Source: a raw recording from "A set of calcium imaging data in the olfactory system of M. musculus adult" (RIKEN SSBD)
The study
The authors use in vivo two-photon GCaMP imaging at several stages of the adult mouse olfactory system to compare activity during nasal airflow (natural breathing, artificial sniffing or continuous flow) and during odors at several dilutions.

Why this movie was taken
It is one trial of a series with guaiacol or acetophenone under periodic or continuous airflow; here the labels indicate acetophenone 1:100 with periodic airflow, one artificial sniff per 0.6 s (inferred). The tissue is the olfactory bulb, mitral/tufted cells, inferred to be their dendrites in glomeruli. Both panels show the same 509 x 24 µm strip (0.66 µm per pixel, enlarged 3x). Top, gray: GCaMP fluorescence, brighter when calcium rises. Bottom: change from the 47-52 s mean, blurred by 4 µm: black none, red +30%, yellow +80%, white +150% or more, blue -25%, cyan -50%. Frames are 0.106 s apart, each the mean of 3 scans, from 47.0 to 68.8 s of a 76 s recording. Stimulus times and sniff phase are not recorded; onset near 54 s is inferred from sampled trials of the series. Motion and bleaching are not corrected, and the narrow strip shows only part of the field.

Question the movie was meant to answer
Does activity along the strip follow the sniff cycle, and does it change, where and in which direction, around the odor period?

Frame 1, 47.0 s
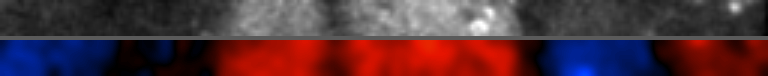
The strip crosses the apical dendrites of mitral and tufted cells, the output neurons of the olfactory bulb. In each glomerulus, sensory axons expressing one odorant receptor release glutamate onto these tufts, while periglomerular and short-axon cells inhibit them locally and across glomeruli. Other work shows that rhythmic airflow alone can drive the pathway, at least partly because olfactory sensory neurons respond to mechanical pressure [PMC7378796], so each sniff can deliver a pulse of excitation even without odor, and glomeruli differ in their phase within the cycle. Acetophenone should then add receptor-specific excitation, or suppress some glomeruli through lateral inhibition.

The odor has probably not arrived yet. Two neighboring patches of dense dendrites, about 70 and 125 µm wide and probably separate glomeruli divided by a dim gap, hold calcium roughly 25% above their own 47–52 s average. The compact bright bodies at the edge of the wider patch may be juxtaglomerular somata or thick dendrites. Dimmer neuropil beyond the wider patch and at the opposite end sits about 10% below its average, while the far end is mildly raised. So the tufts are not uniformly active: the pattern fits glomeruli caught at different sniff phases, but a single frame cannot separate rhythm from slow drift or tissue motion.

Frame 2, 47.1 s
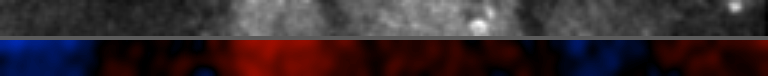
The wider glomerulus loses almost all of its excess calcium signal within a tenth of a second, falling from about 25% above to near its own average, while the narrower neighbor drops less and stays moderately raised at about +15%. Its tufts are probably between pulses of sensory glutamate, with calcium being pumped out and buffered; the slower fall next door would fit a later phase or longer-lasting input.

Two things argue for caution. GCaMP signals usually take a tenth of a second or more just to halve, so such a complete drop is surprisingly fast for calcium clearance alone. The dim neuropil beyond the wider glomerulus also moves back toward average at the same time, and the compact bodies at its edge change appearance. Fine texture within the wider glomerulus stays roughly in place, which argues against a large sideways slip, but a focal shift could contribute. Whether these changes recur about every 0.6 s will test the sniff explanation, although movement locked to breathing or airflow could also repeat.

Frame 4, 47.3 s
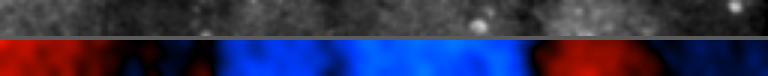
Two sets of glomeruli now exchange activity. The tufts of the narrower and wider glomeruli keep losing calcium, to roughly 20–25% and 30% below their averages, with the wider one leading by no more than a frame. Meanwhile the dendrites just beyond the wider glomerulus, and those at the opposite end of the strip, rise to about +15–20%, the former first. That first region, about 80 µm across with a defined border, is probably another glomerulus, not just the dim neuropil described earlier.

Airflow-driven sensory input probably reaches these glomeruli at different sniff phases; lateral inhibition could sharpen the alternation, but timing alone cannot show that. The earlier concern about an implausibly fast drop weakens, because the wider glomerulus declines over successive frames, losing a little over 40% of its fluorescence in 0.3 s, which a fast GCaMP could report. Compact bodies stay in place, arguing against sideways slip; local focus shifts remain possible. Recurrence near 47.6–47.9 s would support a sniff rhythm.

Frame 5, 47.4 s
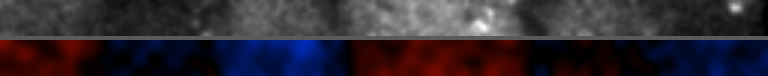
The wider glomerulus now receives a new pulse of excitation. Its tufts go from about 30% below average to slightly above it, near +8%, in a tenth of a second, gaining about half of their fluorescence, while the compact bodies at its edge brighten in place. This rise is faster than the preceding fall, as expected if synchronous sensory glutamate drives calcium entry and slower extrusion follows. The sharp edge at the dim gap points to input shared within one glomerulus, and makes a strip-wide focus shift less likely.

The narrower neighbor has recovered only about halfway and remains about 10% below average, so the wider glomerulus leads slightly again, as it did on the way down. The glomerulus beyond it drops from about +15% to near average as the wider one rises, which keeps them out of phase; different input timing is enough to explain this, without inhibition between them. The upswing fits a cycle of about 0.6 s if it peaks within the next frames, but one return does not establish rhythm.

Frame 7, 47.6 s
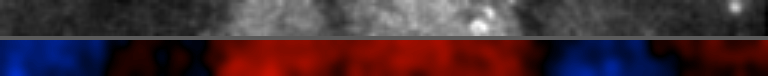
The two central glomeruli complete a return to their starting state, giving the first real support for a sniff-locked rhythm. The wider glomerulus peaks at about +30% near 47.5 s and is already down to about +15%, while tufts of the narrower one have swung from about 20% below average to about +18% and are holding there. The wider one thus runs slightly ahead on both the rise and the fall, by about a frame or less, as expected if sensory axons with different receptors or sensitivities to airflow excite each glomerulus at its own sniff phase.

The outer dendrites on both sides sink to about 10% below average, again opposite to the central pair, while the far end becomes mildly raised, as at 47.0 s. The compact bodies hold position, so sideways slip explains little. One recurrence near 0.6 s matches the inferred sniff period, but repeated cycles are still needed, and cyclic focus motion could contribute.

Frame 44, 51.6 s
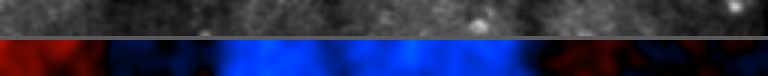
The glomeruli keep cycling much as they did four seconds ago, making a sniff-locked rhythm much more likely. The wider glomerulus swings from about 30% below average at 50.9 s to nearly 30% above at 51.1 s, then back near its trough by 51.4 s. That is a cycle of about 0.6 s, and six such cycles span the interval from its earlier peak near 47.5 s. The narrower neighbor still lags slightly, by about 0.05 s averaged over these cycles, so the timing relationship is stable before the inferred odor onset. In trials of the same field under continuous airflow these glomeruli show no such rhythm before odor, which ties it to the airflow pulses.

My earlier picture of two alternating sets was too simple: after the central pair, dendrites at the far end peak near 51.3 s, then the glomerulus beyond the wider one, and last those at the opposite end. Tufts probably receive airflow-driven input at several phases, perhaps shaped by local inhibition. This graded order, with compact bodies nearly fixed, makes a common focus movement a poor sole explanation, though it may contribute locally.

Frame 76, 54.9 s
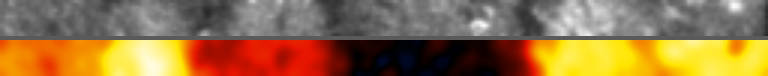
Odor-driven excitation has probably arrived: the tufts gain far more calcium than the airflow rhythm gave them. Dendrites beside the narrower glomerulus, previously dim and nearly flat, start rising near 54.5 s, approach +150% by 54.8 s and remain above +100%. Their sharp borders suggest a separate glomerulus about 60 µm wide, probably with receptors sensitive to acetophenone. The glomerulus beyond the wider one and the far end follow, reaching roughly +100%, against airflow peaks of only about +10–15%. The opposite end rises last, to about +55%.

The narrower glomerulus is excited too, to about +57% against airflow peaks near +20%, and it now rises before the wider one, reversing their earlier order, perhaps because odor brings its input forward in the sniff. The wider glomerulus peaks at only about +40%, against nearly +30% with airflow, and is already back near average. That small gain need not mean weak odor drive: under continuous airflow, in other trials, acetophenone roughly doubles its fluorescence, so here airflow probably already takes it near its ceiling. Nothing is clearly suppressed yet. Compact bodies hold position and the far-end body brightens proportionally less than surrounding dendrites, so focus motion explains this poorly. Later cycles must show whether the elevation persists.

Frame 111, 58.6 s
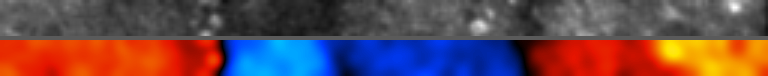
Sustained odor activity now combines excitation in most glomeruli with suppression in one. The narrower glomerulus peaks at about +57% in the first odor sniff, loses ground with every sniff, and from about 57 s lies below baseline throughout the cycle, now at about −15 to −40% with only a weak rhythm left. Weakening glutamate release from its sensory axons could explain this; other work found that suppressed calcium in these tufts nearly always came with suppressed glutamate input [PMC8059884]. Inhibition of the tufts by periglomerular or short-axon cells recruited nearby is the alternative, and these frames cannot separate the two.

The wider glomerulus swings from about −20% to +43%, modestly above its airflow range, and unlike its neighbors it does not wane, as a response near its ceiling would behave. The presumed acetophenone-sensitive glomerulus stays elevated, at about +40 to +100%, below its initial near +150%, as adaptation or growing inhibition would produce. The far end stays raised too, but dendrites between it and the wider glomerulus return near baseline each cycle, so their odor response is mainly phasic.

Round bodies between the excited and suppressed glomeruli, probably juxtaglomerular somata, are now conspicuous: their signal grows over the first four or five odor sniffs while the neighboring tufts wane. They sit within the narrow rim where odor-responsive juxtaglomerular cells cluster around an active glomerulus [PMC3578271], and they reappear in the same places with acetophenone in another trial, which makes a chance focus shift unlikely.

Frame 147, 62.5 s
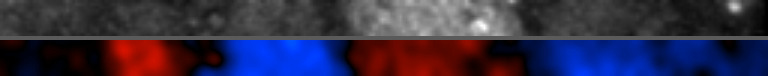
The odor response collapses in every glomerulus after 60.5 s and the airflow rhythm dominates again, most likely because acetophenone has ended: the drop comes together along the strip after about ten odor sniffs, and at the same time in other trials, whereas adaptation should differ between glomeruli. The collapse overshoots. The wider glomerulus barely responds to the next sniff, peaking near −8% at 60.8 s and sinking to about −38%, before rebuilding to only about +15%; the narrower one reaches its deepest suppression, about −45%, and nearly loses its rhythm until 61.5 s. Fatigued sensory axons or lingering inhibition would fit. The opposite end keeps cycling through this moment, so airflow itself was not interrupted.

The far end now stays slightly below baseline throughout the sniff, and the glomerulus before it does not quite reach baseline. Only the presumed acetophenone-sensitive glomerulus stays above baseline throughout, at about +5 to +50%, as lingering odor or slow recovery would produce. The juxtaglomerular bodies beside it have dimmed, supporting odor-related activity.

The narrower glomerulus is partly released: its tufts swing from about −40% to +10%, still short of their pre-odor peaks. They now peak about 0.3 s from the wider glomerulus, half a sniff away, against 0.05 s before odor, alongside their excited neighbor. Weakened early sensory drive or inhibition curtailing it could leave only a later input, but half a cycle cannot tell delay from advance.

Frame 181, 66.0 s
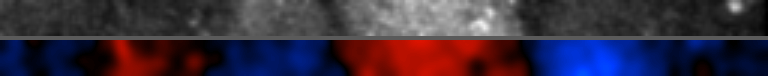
The glomeruli keep recovering from the odor at different rates, while the airflow rhythm continues at about 0.6 s. The narrower glomerulus has escaped suppression: by 64–65 s its tufts peak at about +33%, above their pre-odor peaks of about +20%, with troughs near −25%, and the peaks begin to ease again toward 66 s. They still fall half a sniff from those of the wider glomerulus, however, so weakened drive alone, which I suggested earlier, no longer explains the changed timing well. Lasting changes in local inhibition or in the timing of sensory input are more likely; a rebound from inhibition could explain the extra amplitude.

The presumed acetophenone-sensitive glomerulus stays above baseline, but its range has eased to about +5 to +35%, as residual odor or slow recovery would produce. It now cycles with the airflow, in step with the narrower glomerulus and the opposite end, which is again rhythmic, up to about +20%. By contrast, the glomerulus beyond the wider one only reaches baseline, and the far end stays slightly low, consistent with lingering fatigue or inhibition. The wider glomerulus reaches about +20%, short of its pre-odor peaks, but the gain next door makes uniform bleaching a poor explanation. The small bodies near the acetophenone-sensitive tufts are the ones seen during odor, now dimmer and in place, which argues against focal drift.

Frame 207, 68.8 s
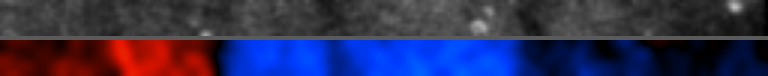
The airflow rhythm persists to the end, but recovery from odor is uneven. The wider glomerulus still swings from about −30% to +25% and back within roughly 0.6 s, so its sensory drive and calcium clearance remain intact. The narrower glomerulus, after its strong rebound around 64–65 s, is losing activity again: its peaks fall sniff by sniff from about +20% to −7%, with troughs near −35%. They remain close to half a sniff from the wider one's, so neither strength nor timing has settled, which fits lasting inhibition or altered input timing. The same rebound and relapse occur in another trial of this condition, and tissue texture returns close to its pre-odor state, so sniff-to-sniff variation or focal drift explains it poorly.

The far end now rises slightly above baseline, to about +5%, just after the wider glomerulus as before odor, which suggests that fatigue or inhibition is lifting there. The glomerulus between them stays below baseline for most of the cycle. The presumed acetophenone-sensitive tufts remain at about +5 to +35%, little changed from 66 s, so their return to the flat pre-odor state is slow. The opposite end reaches about +20%, near its airflow range.

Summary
Mitral and tufted cell dendrites gather in glomeruli, where sensory axons excite them and periglomerular and short-axon cells can inhibit them. Before odor (47.0 to about 54.4 s), several glomeruli cycled every 0.60 s in a repeatable order. The wider glomerulus led the narrower by about 0.05 s, and the presumed acetophenone-sensitive glomerulus was nearly flat.

From about 54.5 s, that flat glomerulus rose to nearly +150%, and every other region exceeded its airflow peaks, the wider glomerulus least (about +43% against +28%). The narrower one reached +57% in the first odor sniff, then declined sniff by sniff and lay below baseline throughout the cycle from about 57 s. The sensitive glomerulus waned but kept its sniff modulation until about 60.5 s, when activity collapsed along the strip, probably because odor ended.

The collapse overshot: the wider glomerulus nearly missed a sniff and the narrower one reached −45%. The wider glomerulus then regained its rhythm. The narrower one rebounded above its pre-odor peaks at 64–65 s and declined again, half a sniff out of step with the wider one. The far end dipped and then recovered, and the sensitive glomerulus remained rhythmic and raised. Receptor-specific drive plus local inhibition would explain this diversity, but inhibition was not measured.

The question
Largely yes. Activity repeats every 0.60 s, matching the inferred sniff period, and glomeruli differ in phase. The rhythm is absent before odor in two acetophenone trials of this field under continuous airflow, and the tissue texture hardly moves within the cycle, so pulsed airflow rather than motion is the likely driver. Without a sniff record, absolute phase remains unknown.

Change around the inferred odor period is clear and local. The sensitive glomerulus rises strongly (54.5–60.5 s), as do the far end and the glomerulus before it, and the opposite end more modestly. The wider glomerulus gains a little. The narrower one rises, then falls below baseline, rebounds and declines again. A second trial of this condition repeats these events nearly exactly, so drift is unlikely. Odor timing is inferred, and no odorless air-switch trial was seen.

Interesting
1. The sensitive glomerulus has almost no airflow rhythm before odor but keeps a 0.6 s rhythm for eight seconds after the main response falls. It recurs in the second trial; under continuous airflow only a small, mostly steady elevation remains. Residual odor carried by each sniff or lasting sensitization to airflow could cause this. The change is clear, its cause uncertain. Test with blank-air trials, odor concentration measurements and imaging of sensory terminals.

2. The narrower glomerulus goes from excitation to suppression, rebound and relapse, and ends half a sniff from its earlier timing. I am fairly sure of both changes, since they repeat, but not whether the timing is delayed or advanced. Falling glutamate input [PMC8059884] or inhibition could be responsible. Under continuous airflow the same odor first excites it more strongly and then leaves it about 30–38% below baseline for several seconds. Test with glutamate imaging and local GABA receptor block.

3. The wider glomerulus looks almost indifferent to acetophenone here, yet under continuous airflow it is strongly excited, to about +100%. Airflow drive and odor drive therefore converge on it, and with pulsed airflow it probably starts near its ceiling, so a weak odor signal need not mean weak odor sensitivity. I am fairly sure of the contrast, less of the ceiling. Test with odor dilutions, graded airflow and a lower-affinity indicator.

